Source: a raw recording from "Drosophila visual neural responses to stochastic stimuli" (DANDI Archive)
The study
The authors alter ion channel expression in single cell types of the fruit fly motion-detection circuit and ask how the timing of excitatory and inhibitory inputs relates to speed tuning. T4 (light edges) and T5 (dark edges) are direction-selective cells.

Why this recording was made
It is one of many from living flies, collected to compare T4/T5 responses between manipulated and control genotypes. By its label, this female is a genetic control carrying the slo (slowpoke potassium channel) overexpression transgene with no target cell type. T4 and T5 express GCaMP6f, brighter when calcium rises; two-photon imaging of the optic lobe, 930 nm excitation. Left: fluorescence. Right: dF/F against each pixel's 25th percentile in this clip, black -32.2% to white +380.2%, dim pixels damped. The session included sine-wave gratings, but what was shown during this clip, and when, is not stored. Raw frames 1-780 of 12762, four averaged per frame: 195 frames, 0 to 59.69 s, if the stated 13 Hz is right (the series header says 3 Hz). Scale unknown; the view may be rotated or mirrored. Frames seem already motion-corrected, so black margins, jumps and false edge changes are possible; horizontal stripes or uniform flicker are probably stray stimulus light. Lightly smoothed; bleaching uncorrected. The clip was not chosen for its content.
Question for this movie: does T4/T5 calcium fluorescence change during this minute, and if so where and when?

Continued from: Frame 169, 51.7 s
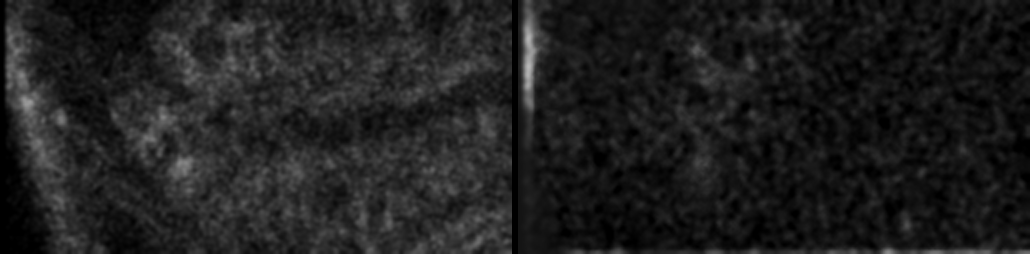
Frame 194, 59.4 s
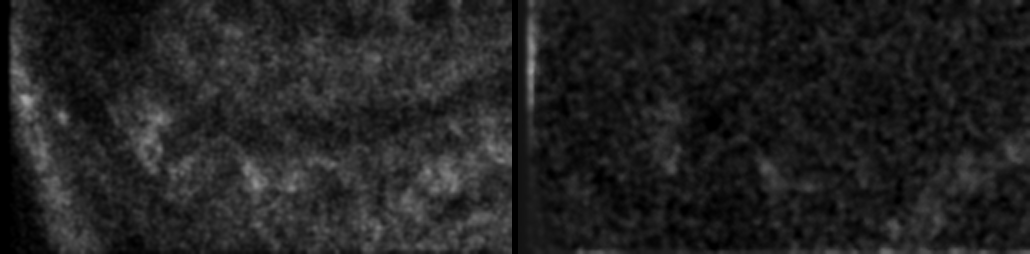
T4/T5 arbors near the side strip idle at a low level for several seconds, then a short front runs along the lower band's far margin, away from the strip. From 52 to 55.4 s GCaMP6f stays weakly raised in both bands near the strip, as if drive there were weak but sustained. Most of this subsides by 56.9 s, though the loops nearest the strip stay slightly raised.

An oblique row of compact clusters then lights in order. The one nearest the strip, at the lower margin, is active at 57.5 s and the next joins at 57.8 s, while the farthest reach one of the strongest responses of the minute at 58.2 s, with a fainter process continuing to the field edge. By 58.5 s the near clusters are dimming while the far ones stay bright. The row lies in the margin side of the band used by the fronts that left the strip at 12.3 and 24.6 s, so neighbouring columns of one direction subtype were probably driven in turn. The upper band's far end and a mid-band cluster rise only weakly.

By 59.4 s the row has fallen to a faint, diffuse remnant, roughly as expected for brief input followed by calcium clearance, while the mid-band cluster and a patch at the field edge stay slightly active. The strip shows little gain, so a broad plane shift is an unlikely cause.

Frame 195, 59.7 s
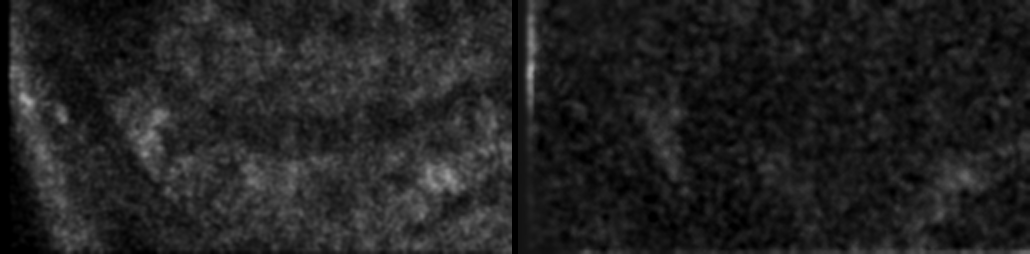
T4/T5 arbors end the minute near rest, with only weak activity left. The mid-band cluster and the field-edge patch, both slightly raised at 59.4 s, lose a third or more of their signal within one step, as expected if brief input has ended and calcium is being cleared. The remnant of the oblique row far along the lower band persists, and a small focus within it is slightly brighter, but the gain is close to frame-to-frame noise, so I would not call it a new response. Arbors nearest the side strip stay weakly raised.

Over the minute, T4/T5 calcium clearly changed: local groups responded strongly, and fronts crossed the lower band away from the strip from 12.3, 24.3 and 57.5 s and toward it from 33.2 and 45.5 s, with quiet periods between. Opposite fronts used different sides of the band. This fits changing local motion drive on a retinotopic map with direction-specific layers, but without stimulus times, neither direction tuning nor any effect of the uninduced slowpoke transgene can be judged.

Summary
T4 and T5 neurons compute motion direction by combining excitatory and inhibitory inputs with different timing, and GCaMP6f reports the resulting calcium in their retinotopic arbors. In this control fly, arbors at the band ends nearest the side strip responded from about 0.6 to 7 s, strongest near 2.8 s, and again from 12.0 s, when a front passed along the lower band away from the strip until about 13.5 s. After several quiet seconds, the far end became active from 21.5 s, and a second front left the strip from 24.3 to 25.5 s. The strip-end arbors then responded for about seven seconds, strongest near 28.0 s. Fronts ran toward the strip from 33.2 to 34.8 s and from 45.5 to 47.1 s, and a short one ran away from it from 57.5 to 58.5 s. Brief local responses came at 36.6–37.8 and 48.9–50.5 s. Changing motion drive across visual space is the probable cause.

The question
Yes: fluorescence changes clearly, in local groups. The strip-end arbors are active near 2.8 s, at 12.0 s, from 25.2 to about 33 s and from 34.2 to 36 s. Far-end arbors respond near 9, 13.2, 22.2, 32.9, 37, 45.5 and 58.2 s, and mid-band arbors at 13.2, 33.8 and 46.2 s as fronts pass. Most arbors are quiet from 16.5 to 21.5 and 38.8 to 45 s. Local, moving patterns cannot be stray light. A weak, uniform background does follow what is probably the screen: it rises near 9–13 and 32–35 s, falls near 20–25 and 45–51 s, and rises again from 57 s, with much the same course in three other flies of the dataset. The fronts fall in or close to these changes, so they are probably stimulus-driven. The strip and thin process also brighten, though small plane shifts may add to their gain. The movie cannot assign signals to T4 or T5, identify stimuli or test the transgene.

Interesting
1. Opposite fronts took different routes: those leaving the strip (12.3, 24.3, 57.5 s) ran along the lower band's lower margin, and those approaching it (33.2, 45.5 s) along its lane-facing side. These may be adjacent lobula plate layers, where T4/T5 subtypes with opposite preferred directions end (PMC5582866). I am confident of the routes, moderately of the identity. Subtype-specific GCaMP with edges moving both ways would test it. Fronts during brightening might be T4 and those during dimming T5; light and dark edges shown separately would tell.

2. Strip-end arbors stayed active for about seven seconds from 25.2 s, fading at first with a time constant near 7 s, but near 1 s after 13 and 35 s. Sustained drive explains the longer response better than slow calcium clearance; I am fairly sure. They also dimmed below their usual level in both quiet spells, while the background was bright, and recovered abruptly, which suggests tonic drive when the scene is dark. Timed bright and dark screens, with voltage imaging, could separate these.

3. The thin process and strip followed the nearby arbors closely through the minute, in tissue positions that differed between 12.6, 28.3 and 34.5 s, and the process decayed slightly faster after 35 s. Shared calcium in connected neurites is therefore likelier than plane shifts, though both may add. Volumetric imaging with a calcium-insensitive red marker, plus single-cell labelling, would decide.

